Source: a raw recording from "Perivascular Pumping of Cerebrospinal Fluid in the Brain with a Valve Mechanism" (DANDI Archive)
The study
The authors image penetrating branches of the middle cerebral artery by two-photon microscopy in living mice, at depths of 0 and 100 µm, and ask how arterial wall motion could move cerebrospinal fluid along the spaces around these vessels.

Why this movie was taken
It is one of many recordings made with whisker air puffs to study functional hyperemia, the blood-flow response to neural activity. It was not chosen for what it shows and may be uneventful. It is recording 5 of male C57BL/6JRj mouse 309, 104 days old, at 0 µm, the upper plane. FITC dye in the blood makes vessel lumens bright, so their width reports vessel diameter; vessel walls and cerebrospinal fluid are not labelled. There is one grayscale panel: the round profile near the centre is the penetrating artery in cross-section, and the other vessels are not identified. Baseline 0 to 30 s, air puffs 30 to 60 s (protocol timing), no stimulus 60 to 91 s. Each of the 180 frames averages 30 raw frames (about 0.5 s), so heartbeat pulsation is not resolved. Contrast is fixed, gamma 0.8, enlarged 3x; motion and bleaching are uncorrected. Comb-like edges are a scan artefact. Scale is not recorded; the view may be rotated or mirrored.

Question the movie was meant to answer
Does the diameter of the penetrating artery change during or after whisker stimulation, and if so, when and how?

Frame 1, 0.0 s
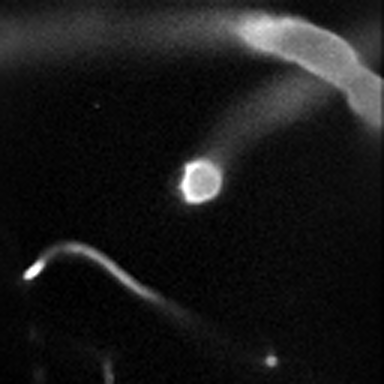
The penetrating artery carries blood from the pial surface down into the cortex, and its calibre is set by ring-like smooth muscle that is unlabelled here. The FITC plasma shows only the lumen, a compact, nearly round profile with a slightly angular flank. Its bright rim around a dimmer core probably reflects red cells, which exclude the dye, travelling centrally inside a plasma-rich sleeve. A blurred limb runs from the artery toward the large surface vessel, probably its out-of-focus upstream segment, though one plane cannot prove the connection. The thin curved vessel is capillary-like in calibre, but its identity is not established. The dark tissue between vessels shows that most of the dye is staying in the blood.

In other work, whisker deflection activates barrel cortex, and signals from neurons, astrocytes and endothelium relax arterial muscle within seconds, widening the lumen and raising flow. Such widening would also push on the fluid-filled space around the wall, which is why its timing matters for cerebrospinal fluid movement.

The animal is now in unstimulated baseline, with air puffs due at 30 s. The lumen is open and supplies the reference width, but one frame cannot reveal how much tone the muscle holds or whether it is already oscillating through spontaneous vasomotion.

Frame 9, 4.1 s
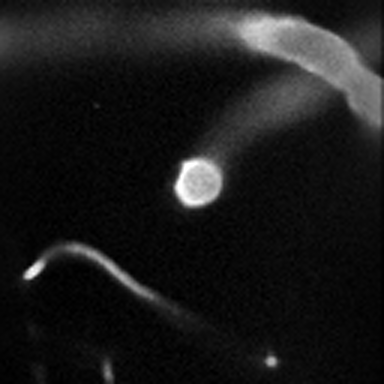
The penetrating artery is dilating during unstimulated baseline: its lumen widens by about 11%, slowly at first and steeply from about 2 s, with no sign of reversal yet. The side facing away from the blurred limb moves outward while the opposite side barely shifts, and the angular flank becomes rounder. Ring muscle is probably relaxing and letting blood pressure push the wall out, more easily where the surroundings yield.

With air puffs still 26 s away, this is not whisker-evoked. Spontaneous vasomotion is possible, but so is a movement or arousal change, which in other work drives much of the apparently spontaneous arterial signal (PMC8802326). In two other recordings from this mouse the penetrating artery also widens within the first few seconds, so the start of scanning may itself rouse the animal; behaviour is not recorded here. The large surface vessel and the capillary-like vessel keep their width and position, which argues against whole-field drift or a general brightening of the dye, although a small focal shift along an oblique artery is not excluded.

The first frame is therefore a poor single reference width; the baseline itself is moving.

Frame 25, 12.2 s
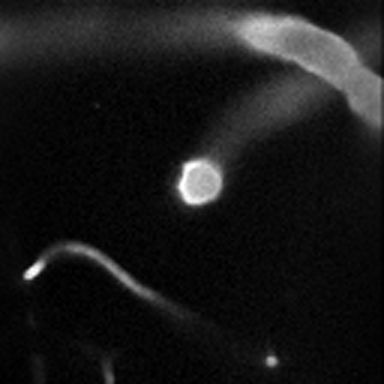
The penetrating artery is constricting again, giving back about half of its earlier dilation while the animal is still unstimulated. The lumen is widest only briefly, at about 4 to 4.6 s, then narrows slowly and almost steadily, ending 5 to 6% below its peak with no clear end yet. The fall is much slower than the rise. The side that bulged outward is the one that retreats, while the side facing the blurred limb stays almost fixed and the angular flank returns. Ring muscle is probably regaining tone and pulling in the more mobile part of the wall.

A steep rise followed by a slow decay looks more like a single evoked or arousal-linked transient than a symmetrical oscillation. Spontaneous vasomotion, which in other work swings at around 0.1 Hz, remains possible, and one swing cannot establish a rhythm. The large surface vessel and the capillary-like vessel hold their width and place, so a whole-field focus shift is unlikely. Any whisker-evoked response must therefore stand out from swings of this size.

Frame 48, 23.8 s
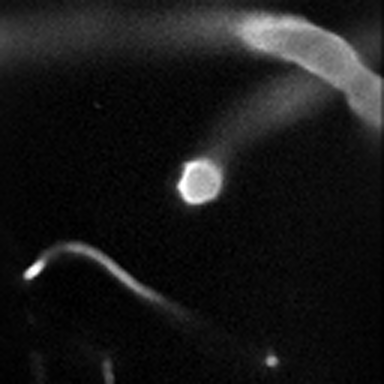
The penetrating artery finishes its slow constriction and then makes one small swing, so its ring muscle is still adjusting tone during unstimulated baseline. The lumen narrows by another 3 to 4% until about 19 to 20 s, completing the decay of the early dilation, then widens by about 2% near 22 to 23 s and starts to ease back. The small swing again comes from the flank facing away from the blurred limb. The angular flank is distinct at the narrowest point, as it was before the early dilation, which suggests a persistent local feature of the wall or its attachments that smooths out when the vessel is stretched.

A regular 0.1 Hz rhythm should have produced about one more full cycle of the earlier size here, and none appears. That weakens my reading of the first swing as sustained vasomotion: a single transient, perhaps from arousal or movement, is at least as plausible, although cerebral vasomotion also comes in intermittent bursts (PMC12361817). The large surface vessel and the capillary-like vessel keep their calibre too. This quieter period gives a better pre-stimulus reference than the peak of the early dilation, with the puffs due in about 6 s.

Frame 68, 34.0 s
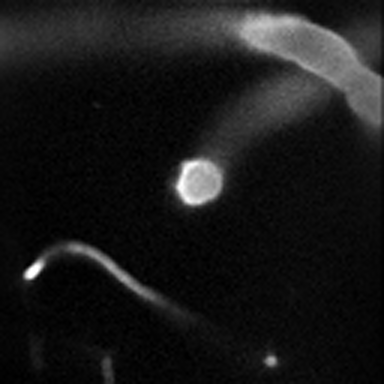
The penetrating artery begins to dilate about 2 to 4 s after the scheduled start of the puffs. Its lumen drifts narrower by about 3% between 23 and 31 s, edges outward from about 32.4 s, then widens steeply between 33.4 and 34.0 s to about 6% above its pre-puff width. The angular flank moves out most and is losing its notch, as in the early dilation, so the same compliant part of the wall is probably yielding as ring muscle relaxes.

The blurred limb strengthens from about 32.4 s, roughly a second before the artery's steep widening, while the large surface vessel widens by only 2 to 3%. That would fit relaxation starting in the upstream segment, although in other work evoked dilation spreads upstream from the arterioles (PMC7481125), and blur or a slight focal shift prevents a firm order.

The delay fits functional hyperemia, and in two other recordings from this mouse, one of them at 100 µm, the penetrating artery also starts to dilate 2 to 4 s after the scheduled puff onset. In this trial the change is still smaller than the unstimulated dilation, so coincidence remains possible until it grows or persists.

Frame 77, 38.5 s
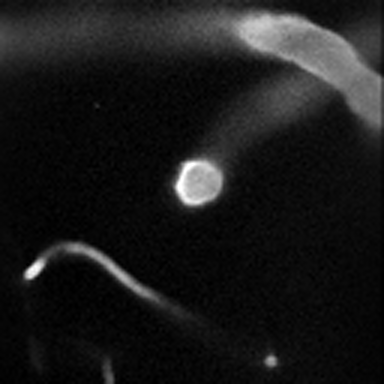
The penetrating artery reaches its full dilation within a second and then begins to constrict while the scheduled puffs continue. Its lumen gains another 4 to 5% and peaks at about 35 s, roughly 11% above its pre-puff width, stays near that for about a second, then narrows steadily from 36 s to about 8% above by 38.5 s. Ring muscle has probably reached its lowest tone around 35 s and is already starting to recontract. The flank facing away from the blurred limb accounts for most of both movements, while the wall facing the limb hardly shifts.

This time course, a steep rise and an early slow fall, closely resembles the unstimulated dilation at the start, which peaked at a similar size. The latency makes functional hyperemia likely, but one trial cannot settle it. The limb does not clearly widen further, while the large surface vessel is wider by a few percent at most. Slight changes in how neighbouring fine vessels come into view suggest a small focal shift, but the change in the artery is much larger than any shift of the field.

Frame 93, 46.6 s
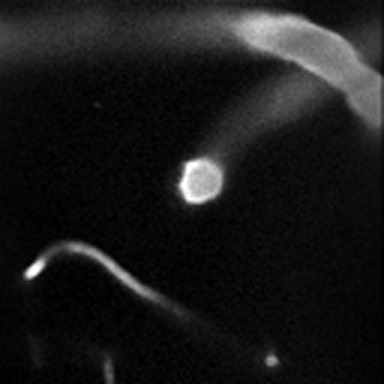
The penetrating artery keeps regaining tone although the scheduled puffs still have about 13 s to run. Its lumen narrows gradually, without an abrupt step apart from a brief pause near 44 to 46 s, losing about 8% across the axis that includes the mobile flank but much less along the other, or 4 to 5% in mean diameter. Only about a quarter of the peak dilation is left. The flank facing away from the blurred limb draws inward and its corner sharpens, so the same part of the wall that yielded is being pulled back as ring muscle probably recontracts.

Barrel cortex often adapts to repeated deflection, so a fading dilator drive could explain this early decline, as could a myogenic rebound. A spontaneous swing ending by chance fits too, since the early baseline dilation reversed similarly slowly.

The large surface vessel keeps its calibre within a few percent, while the limb is too blurred to show whether it constricts as well. A slight focal shift could contribute a little.

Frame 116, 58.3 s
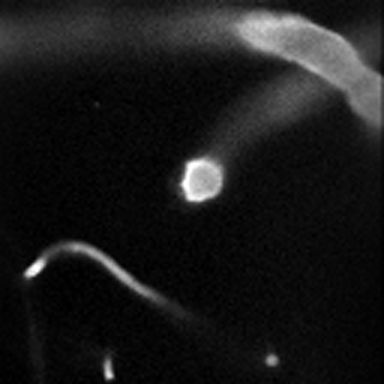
The penetrating artery keeps constricting slowly under the scheduled puffs, losing roughly another 3% of its mean diameter. Added to the earlier decline, this brings the lumen back to its pre-puff width before the puffs are due to stop. The drift is slow but consistent. It again comes mainly from the flank facing away from the blurred limb, whose notch deepens as ring muscle probably regains tone and the wall there is less stretched.

The dilation was therefore transient, not sustained for the 30 s of stimulation. In awake mice elsewhere, arteriole dilation instead progresses as whisker stimulation is sustained (PMC9780254), so a late component is missing here. Adaptation of the cortical response, or a myogenic or vasoconstrictor counter-response, could produce this, but so could an arousal-linked or spontaneous swing that happened to overlap the puffs.

The large surface vessel keeps its calibre within a few percent. A neighbouring fine vessel abruptly becomes about twice as bright at 52 to 53 s and stays so, probably because nearly cell-free plasma fills it, although other faint vessels also come into view and suggest a small focal shift. There is no clear undershoot yet.

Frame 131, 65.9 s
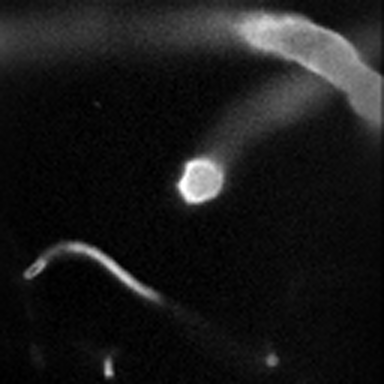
The penetrating artery stays near its pre-stimulus calibre as the puffs end, then begins to dilate about 5 s later. Its lumen is narrowest at about 60 s, drifts wider by about 2% by 63 s, then widens by 3 to 4% between 64.9 and 65.9 s, with the mobile flank moving out most, so ring muscle is probably relaxing again. No clear undershoot follows the puffs. A new dilation this long after stimulation resembles the unstimulated one at the start, which strengthens spontaneous vasomotion or arousal as an alternative for the earlier response too.

At the same moment, the capillary-like vessel changes behaviour. Until now red cells passed too fast to be seen singly in half-second averages, as expected where capillaries carry around 30 cells per second (PMC4775210, olfactory bulb), so plasma and cells blurred into an even tone. At 65.9 s its bright end gains a dark core with a thin plasma rim and its far end darkens, so cells that exclude FITC have slowed enough to survive averaging. Another fine vessel also starts to flicker at about 65.4 s, which suggests slower flow shared by nearby capillaries. Faint vessels come and go around 60 to 64 s, so a small shift or movement could contribute. The large surface vessel keeps its calibre.

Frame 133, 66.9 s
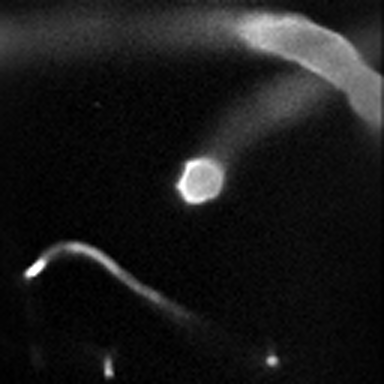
Slow-moving blood cells in the capillary-like vessel advance from its faint far end toward its bright end. The dark, dye-excluding stretch at the far end at 65.9 s lies partway along the vessel at 66.4 s and nearer the middle at 66.9 s, with FITC plasma refilling behind it. That is why the far end brightens while the middle dims, with the course unchanged. It is probably a cluster of red cells, or a white cell with red cells queued behind it; the dye cannot tell them apart. The dark core that occupied the bright end at 65.9 s is gone by 66.4 s, and plasma fills that stretch, so that cell or cluster only passed slowly and did not lodge.

The steps cover about three vessel widths per half second, far slower than the flow that blurred evenly before 65 s. The far-end fading I linked to focal shift is therefore better explained by passing cells.

The penetrating artery widens by about another 1%, with its corner still distinct. The slowing began together with this dilation, but nothing shows that one caused the other.

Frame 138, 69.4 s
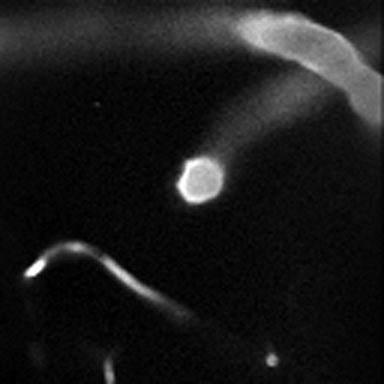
The capillary-like vessel carries an uneven train of blood cells and plasma toward its bright end. The dark stretch that was in the middle reaches the part past the crest at 67.4 s, and the bright end dims and becomes patchy at 67.9 to 68.4 s as these cells probably arrive, before FITC plasma refills it. A second gap enters from the far side, interrupts the middle at 68.4 s, fades and shifts at 68.9 s, and lies just past the crest at 69.4 s. Each gap is probably one or a few dye-excluding cells moving slowly, since fast cells would blur out in the averaging. The successive positions advance in one direction by roughly similar steps, so they are more likely the same clusters than unrelated ones.

A neighbouring fine vessel that had stayed bright with plasma dims and becomes uneven from 68.4 s, as cells probably re-enter it, so slow, uneven traffic is not confined to one capillary.

The penetrating artery widens by about another 1.5% to a peak at 68 to 69 s, about 6% above its width just before this dilation, then levels off, so its ring muscle has probably reached its lowest tone after the puffs.

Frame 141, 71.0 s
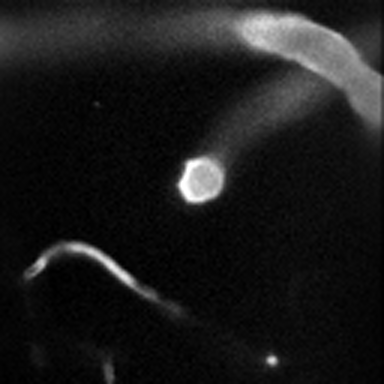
The capillary-like vessel keeps moving cells and plasma from its faint far end over the crest toward the bright end. The gap just past the crest at 69.4 s is at the crest by 69.9 s and between crest and end by 70.4 s, and at 71.0 s the end shows a dark core with a thin plasma rim, so the cluster has probably arrived there. The leading edge of the plasma-rich stretch follows it over the crest, and a new gap opens behind that plasma toward the far end.

An advance of about three vessel widths per step is very slow for a cortical capillary, and only at such a speed can half-second averages show single clusters. Unlinked cells sampled at these steps could mimic movement, but several gaps in a row shift the same way.

The penetrating artery has begun to constrict, narrowing by about 1% from its level at 69.4 s as ring muscle probably starts to regain tone. So small and slow a change does not account for the reshuffling in the capillary.

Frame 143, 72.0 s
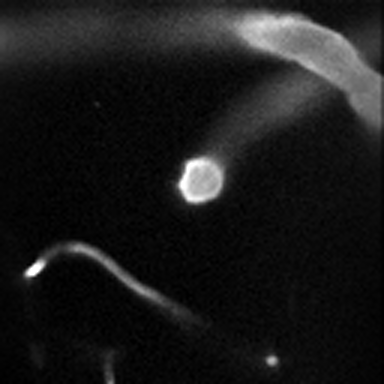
The capillary-like vessel passes a longer cell-rich stretch into its middle while its bright end holds nearly cell-free plasma. By 71.5 s the dark core at the end has gone and FITC plasma fills that stretch, staying there at 72.0 s. The gap that lay behind the plasma at 71.0 s broadens and moves nearer, so that by 72.0 s the middle is dimmer over much of its length. Cells spread along this stretch, each moving a little during the half-second average, would give that fairly even dimming, although slow mixing of cells and plasma could too.

The shift is again from the far end toward the bright end, in line with the flow direction I gave at 71.0 s. The plasma filling the end probably followed the cluster that had just passed through it.

The penetrating artery keeps constricting slowly, by about another 1%, as ring muscle probably regains tone.

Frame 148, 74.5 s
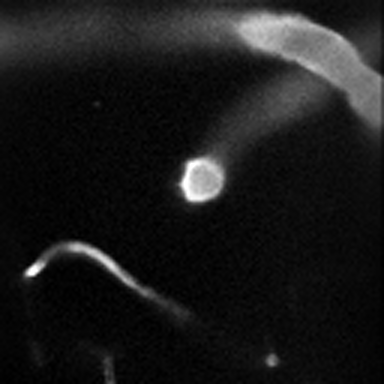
The penetrating artery has lost most of its renewed dilation: its lumen narrows by about 2.4% in these 2.5 s, leaving roughly a quarter of the rise that began at 65 s. The mobile flank moves inward and its notch sharpens, so ring muscle is probably regaining tone at much the same slow pace as after the earlier dilations.

The capillary-like vessel keeps carrying alternating packets of plasma and dye-excluding cells, and neither becomes lasting. At 72.5 s a dark core with a plasma rim returns at its bright end, and the cell-rich stretch now lies just past the crest; it is nearer the crest at 73.0 s and gone by 73.5 s, when plasma runs from the crest through the middle. By 74.5 s the stretch toward the far end turns narrow and patchy, probably as new cells enter it. The order again fits flow toward the bright end.

The short stretch between crest and end stays dim whatever fills its neighbours, so it probably lies partly out of focus.

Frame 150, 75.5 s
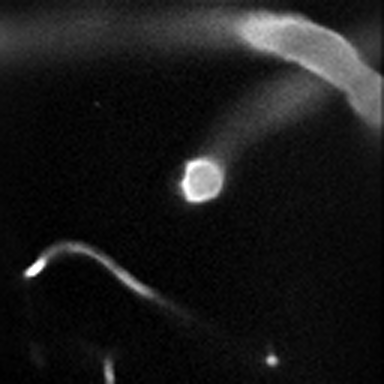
The penetrating artery narrows by another 1% and is now within about 1% of its width just before the renewed dilation, with its notch a little sharper. Ring muscle has therefore probably regained nearly all the tone it lost, about 10 s after that dilation began.

The capillary-like vessel exchanges cells and plasma along its length again. At 75.0 s its bright end is mottled by dark gaps, probably a few dye-excluding cells moving slowly there, while plasma still fills the crest. By 75.5 s the end holds nearly pure plasma, the crest has dimmed, and a new plasma-rich stretch lies in the middle, farther from the end. This fits flow toward the bright end, with the crest's plasma moving into the end and a cell-rich stretch following it, as the earlier gaps did.

Two neighbouring fine vessels also brighten at 75.5 s. Plasma passing through each by chance, or a slight focal shift, could explain that.

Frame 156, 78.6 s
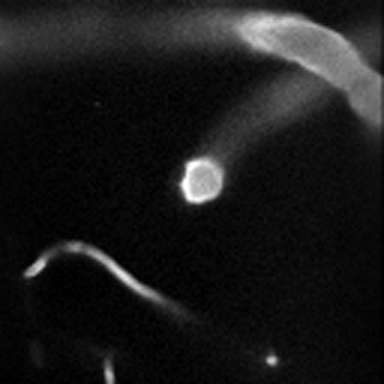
The penetrating artery holds close to its pre-dilation calibre, apart from a small rise of about 1% around 77.5 s that fades again. The renewed dilation is over about 18 s after the scheduled end of the puffs, and ring muscle has probably settled at its resting tone.

The capillary-like vessel keeps passing alternating plasma and cells. The plasma-rich stretch in its middle lies nearer the crest at 76.0 s, and plasma fills the crest by 76.5 s as the bright end gains a dark core, probably an arriving cell. A gap well behind the crest at 77.0 s lies nearer at 77.5 and 78.0 s and close to the crest by 78.6 s, again toward the bright end. The end refills with plasma at 77.5 s, holds dark cores again by 78.0 s, and a fresh plasma stretch occupies the middle at 78.6 s.

Two neighbouring fine vessels flicker out of step, one dim at 76.5 s and the other at 77.0 s. That fits independent cell traffic in each better than the shared focal shift I allowed at 75.5 s.

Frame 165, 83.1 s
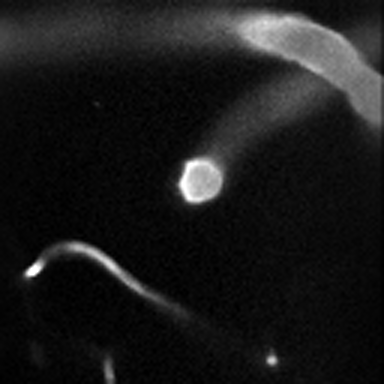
The penetrating artery stays near its resting calibre and then makes a small new widening. Its lumen is level at its pre-dilation width until about 81.6 s, then the mobile flank edges outward and mean diameter rises by about 1.5% by 83.1 s, with a shallower notch and the opposite wall still. Ring muscle may be relaxing slightly, but the change is far smaller than the three earlier dilations.

The capillary-like vessel repeats a pattern: dark cores occupy its bright end at 79.1 and 81.1 s while plasma fills the middle, then plasma fills the end at 80.1 and 82.1 s. Between these times gaps travel the length of the vessel toward the bright end, one from the far side at 79.1 s to near the crest at 80.6 s and another from 81.6 to 83.1 s. Each step covers four to five vessel widths, so flow is somewhat faster than at 69 s. Cell clusters alternating with plasma packets in a one-way stream would produce this. A neighbouring fine vessel gains a dark core at 81.1 s, probably its own passing cell.

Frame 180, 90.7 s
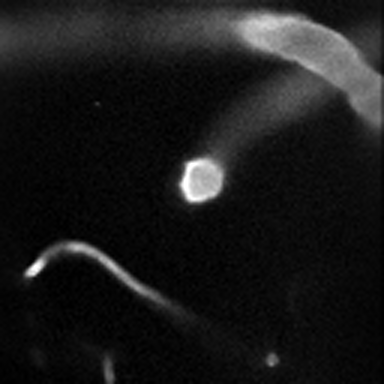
The penetrating artery is almost steady as the recording ends, narrowing by about 1% after 89 s. The flank eases inward and its notch sharpens by 90.7 s, so ring muscle may be regaining the little tone it lost at 83 s.

The capillary-like vessel looks smoother from about 86 s: plasma stays at its bright end and the middle is evenly filled, so red cells may be passing fast enough to blur out again. Slight mottling returns at the end by 90.7 s, and brief gaps could fall between the sampled moments. A neighbouring fine vessel dims in its core, probably as cells pass.

Overall, the artery dilated about 11% shortly after the puffs began and had recovered before they stopped, then dilated again by about 6% from 5 s afterward and recovered by about 75 s. Timing favours functional hyperemia for the first, but the similar unstimulated baseline swing means this single trial cannot separate it from spontaneous vasomotion or arousal.

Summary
Ring-like smooth muscle, unlabelled here, sets the penetrating artery's calibre against blood pressure. FITC plasma shows the resulting lumen. The artery dilates three times, each time with a steep rise over about 2 to 4 s and a slower fall. The first comes without stimulation: it widens by about 11% by 4 s and decays until about 19 s. The second begins 2 to 4 s after the scheduled puff onset, peaks about 11% above the pre-puff width at 35 s, starts to fall from 36 s and is back to that width by 58 s, before the puffs end. The third begins at about 65 s, peaks about 6% wider at 68 to 69 s and is over by about 75 to 76 s. Afterward the lumen varies by only 1 to 2%, and at 90.7 s it is about 2% wider than at 0.0 s. The large surface vessel changes by a few percent at most. Near 65.9 s the capillary-like vessel switches from evenly blurred flow to slow, visible packets of cells and plasma.

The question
Yes, the penetrating artery's diameter changed during and after the scheduled puffs, but this movie alone only partly answers whether whisker stimulation caused it. Dilation began at about 32 to 33 s, peaked at about 11% at 35 s, and faded from 36 to 58 s without a clear undershoot; a smaller dilation of about 6% followed at 65 to 75 s. The onset fits functional hyperemia, and in two other recordings from this mouse the penetrating artery also dilates 2 to 4 s after scheduled puff onset, by about 15% at the surface and 25 to 30% at 100 µm, which makes a stimulus-linked response likely. Still, the unstimulated swing at 0 to 19 s was as large and had the same shape. Those two recordings also show a smaller rise in their first seconds, so the start of scanning may arouse the animal. Body movement is a strong driver of such arterial signals in other work (PMC8802326), and no running or pupil record is available here.

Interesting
First, the artery's wall moves unevenly: at the puff peak the flank facing away from the blurred limb moves out by about a tenth of the lumen diameter, while the wall facing the limb hardly moves. Local tethering or a wider fluid space there could explain this, and would make fluid displacement lopsided. Field drift is far too small to explain it, but an oblique artery with a focal shift could contribute. In another surface recording from this mouse the same flank moves most, though less exclusively. Labelled walls and cerebrospinal fluid, imaged in stacks, would test it.

Second, the capillary-like vessel slows abruptly at 65.9 s, as the third dilation begins, and gaps then travel from its faint far end over the crest to its bright end at about three to five vessel widths per half second, until flow looks smooth again from about 86 s. Other fine vessels flicker more from about the same time, so slowing may be shared locally. I am fairly confident of the direction, less of the cause: a white cell squeezing through, a fall in driving pressure or movement could do it. Fast line scans with labelled red and white cells would test it.

Third, dilation returned about 5 s after the puffs. It could be a rebound, arousal at puff offset, or chance vasomotion; in other recordings of this set late dilations come at varied times, so my confidence in any stimulus link is low. Repeated and sham trials with pupil and movement tracking would decide.

